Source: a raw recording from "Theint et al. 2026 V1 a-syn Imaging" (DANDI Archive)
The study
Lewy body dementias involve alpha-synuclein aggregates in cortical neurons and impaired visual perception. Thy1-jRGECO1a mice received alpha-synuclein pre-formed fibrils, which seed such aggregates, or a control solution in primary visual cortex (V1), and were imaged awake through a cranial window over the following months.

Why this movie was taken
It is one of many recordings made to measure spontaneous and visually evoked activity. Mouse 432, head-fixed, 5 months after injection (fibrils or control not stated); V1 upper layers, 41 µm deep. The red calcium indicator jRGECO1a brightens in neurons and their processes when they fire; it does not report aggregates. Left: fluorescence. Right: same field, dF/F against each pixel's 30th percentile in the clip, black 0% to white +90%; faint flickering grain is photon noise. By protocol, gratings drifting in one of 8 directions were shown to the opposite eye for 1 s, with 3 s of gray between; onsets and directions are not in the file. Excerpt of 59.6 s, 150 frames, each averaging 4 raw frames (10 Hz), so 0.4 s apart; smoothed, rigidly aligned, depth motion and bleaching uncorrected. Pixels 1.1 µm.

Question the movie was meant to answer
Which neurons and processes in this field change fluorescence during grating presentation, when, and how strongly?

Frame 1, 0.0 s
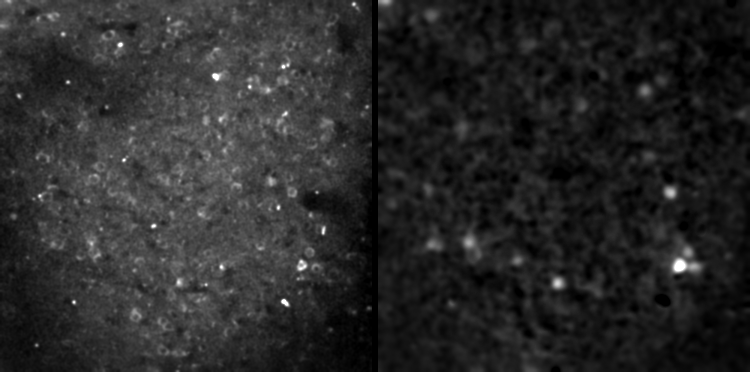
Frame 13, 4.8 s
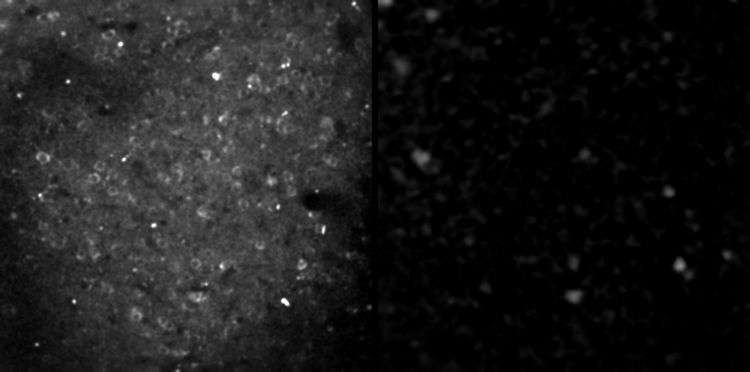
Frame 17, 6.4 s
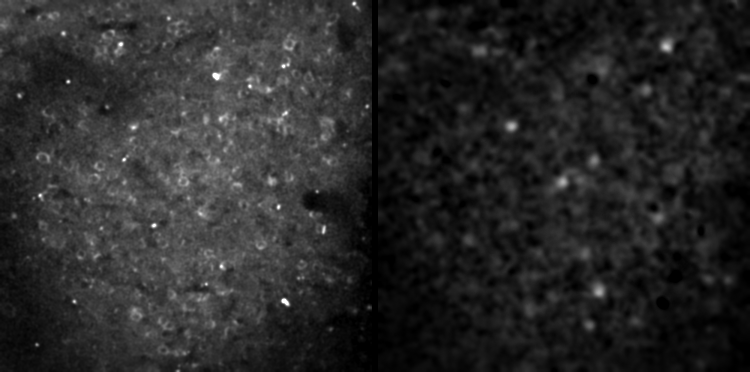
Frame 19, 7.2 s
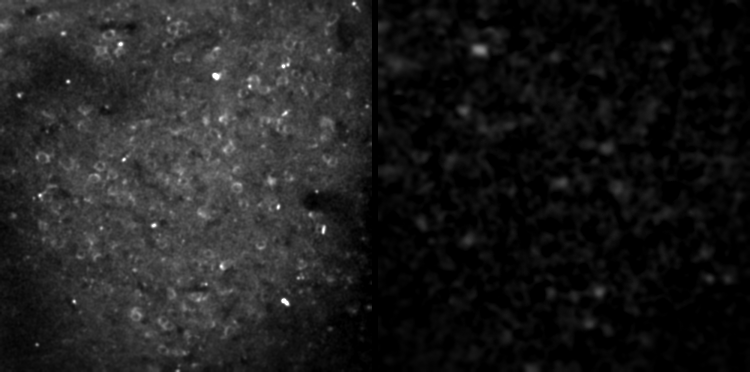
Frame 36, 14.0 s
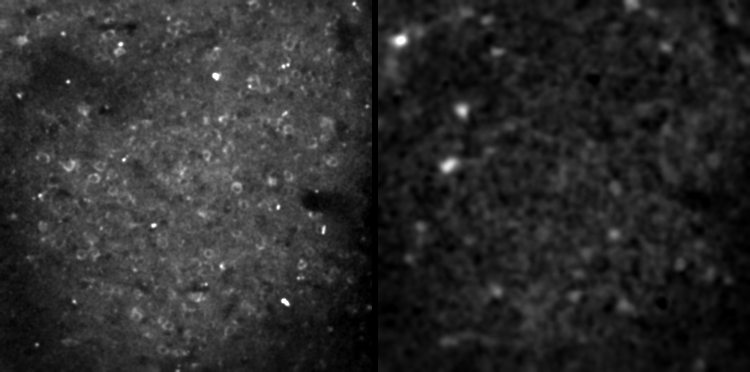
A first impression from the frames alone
A local cluster appears to share one phase of the cycle while its active member changes. Seen: the clustered cell dominates at 0.0, 8.4, 20.4, 25.2 and 40.4 s; it and a touching neighbour are both strong at 32.0 s; at 44.0 s two neighbours are raised while the clustered cell is not clearly raised; at 48.0 and 56.0 s the outer neighbour is at least as bright as the clustered cell; at 36.8-37.2 and 52.4 s the outer neighbour and the fourth profile remain. The positions are fixed and separate, so some late 'pair' events in the notes may be partly a neighbour. Established: in mouse V1 different preferences are largely intermixed, so several touching cells with a shared phase deserve a test. Inference: a microcluster with common input, with members preferring different gratings or adapting at different rates. A slow focus drift could also favour one member late in the clip.

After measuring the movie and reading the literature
Neighbouring visual cells share timing, not strength
In one patch of mouse visual cortex several nearby cells brighten at the same, less common moment of a 4-second visual cycle, somewhat more often than chance would give, but cells of the opposite timing lie among them and their strengths vary independently, so a common input is not shown.

Tests that would show a shared-input microcluster (direction tuning, input mapping, z-stack) cannot be run: onsets, directions and depth data are absent. The claim kept is narrower. In one field, 4 of 5 profiles of the group share a rare response phase, and this is somewhat more local than chance.

The profiles are real and separate. The clustered cell A, two rings about 17 µm off (B, C), F at 44 µm and D at 54 µm keep fixed positions. B and C light up when A is near flat, and the quiet-phase image is stable, so spillover and drift do not explain the pattern.

A, B, D and F brighten at the same point of a 4 s cycle; C does so weakly and unreliably. A fades over the clip (rho -0.65), while B, C, D and F have no significant trend, and a trade-off between A and B is not established (p=0.15).

Across the field 67 of 113 ROIs follow the cycle and 56 peak near the opposite phase. Eight share A's timing, four of them outside the group and three of those far away. Around A, 8 of 12 locked ROIs within 55 px have another phase. So the group is not a uniform patch.

Is it more than chance? Evidence is mixed. With clean masks A-D correlate more than 99.6% of geometry-matched groups, and a scan corrected for place and radius gives p=0.0025-0.06 over 12 definitions. The strict near-pair test is null (1 pair against 0.6-1.2), but it finds a planted cluster only 43% of the time. The group was picked by eye. Once average cycles are removed, A-D do not covary (-0.21 to 0.17), so the excess is shared phase, with no sign of further common drive.

In the spontaneous movie locking is absent (2 of 145). Of 4 other grating movies 2 were testable and neither showed such a group.

Could processing make it? Averaging to 0.4 s blurs onsets but does not create opposite phases; 10 of 11 off-phase cells keep them uncorrected. The 60 s excerpt holds only 15 cycles, so trends and rare-direction cells such as C are poorly sampled, and A's trend may be an excerpt effect. A single plane can hide or mix cells in depth. Display saturation clips A's early peaks.

The nearest opened paper reports weak tuning clustering with a 38 µm length constant in mouse V1; what may be new is only that response timing shows it too. The source paper could not be read, and nothing here bears on alpha-synuclein.

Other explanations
1. A true microcluster with common input. For: ABCD above 99.6% of matched groups (0.366 against 0.096), ABC above 96.4%, ABCF above 95.4%; scan p=0.0025-0.06; 8-30 px pairs 4 against 1.0-1.85 expected, p=0.026-0.105, if ROIs at p<0.05 (hence C) are admitted. Against: with p<0.01 that pair test is null (1 against 0.6-1.2, p=0.43-0.71), but it detects a planted four-cell cluster in only 43% of trials, so its null is weak; residual correlations near zero; 8 of 12 locked ROIs around A differ in phase. The group was chosen after it was seen; one field. Tests needed and impossible here: direction tuning, connectivity or input mapping, z-stack. Probability 0.22.
2. Focus drift exchanging cells. Against: stable template, small shifts, rings present throughout. For: a static bright pair rises a few per cent late, and depth motion is uncorrected. Probability 0.06 as the main cause of the change.
3. Spillover from one cell. B and C fire with A near flat; slope of A into B's far half 0.158, into its mirror position 0.015. The mirror control for C failed to separate (0.59 against 0.30). Probability 0.02.
4. Neuropil subtraction inventing the antiphase. 10 of 11 keep it uncorrected. Probability 0.02.
5. Monitor light leak. Modulation scales roughly with brightness (1.0 at mean 28, 6.6 at mean 150), not one added amount; but the dark vessel also swings by about 19%, not explained. Probability 0.03.
6. Direction tuning explains the changing member. A is above noise in 14 of 15 cycles; no 8-cycle repeat (lag 8 -0.05). Untestable without directions.

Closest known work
Nearest: PMC4974656 (Ringach 2016, opened at passages): orientation and spatial-frequency tuning in mouse V1 is weakly clustered, length constant 38 µm, 74 experiments. Same: weak similarity of near neighbours at a like scale. Differs: known stimuli and tuning; here response phase in one field. Left as new: at most that response timing may show such a bias.
PMC5078743 (opened at passages): horizontal salt-and-pepper with some similarly tuned vertical groups. Same: mixed microarchitecture. Differs: 3D orientation tuning.
PMC4537103 (Funayama 2015, opened at passages): grating flashes give early and delayed responses (about 2 s long). Same: two response times in V1. Differs: the same population reactivates; here mostly separate cells.
PMC2801505 (not opened, search abstract only): in cat V1, 75% of cells shift preferred orientation in the direction of their neighbours. Differs in species and measure.

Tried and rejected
First mask set put neighbours in the neuropil annulus: near pairs came out negatively correlated (-0.195 at 14-20 px) and same-class pairs below chance (0.27 against 0.53 at 8-20 px). Treated as biased; redone in a check. 
My first draft said 'no excess over random neighbours', relying on an 8-30 px test (0.74 against 0.74) that a check shows to be underpowered; with clean masks the matched-group test goes the other way, so the claim is withdrawn. It also counted 'about ten' A-phase cells; 8 is right by half-rise; phase windows give 9-11 at strict locking because they admit later or weaker ones such as (205,341). 
A repeating 8-direction order, suggested by C's events at 0/32 and 12/44 s, was not found. 
ON/OFF assignment failed: the class delay of 1.94 s matches neither 1 s nor 3 s. 
ROI (298,302), phase 3.81 s, is almost midway between the classes.

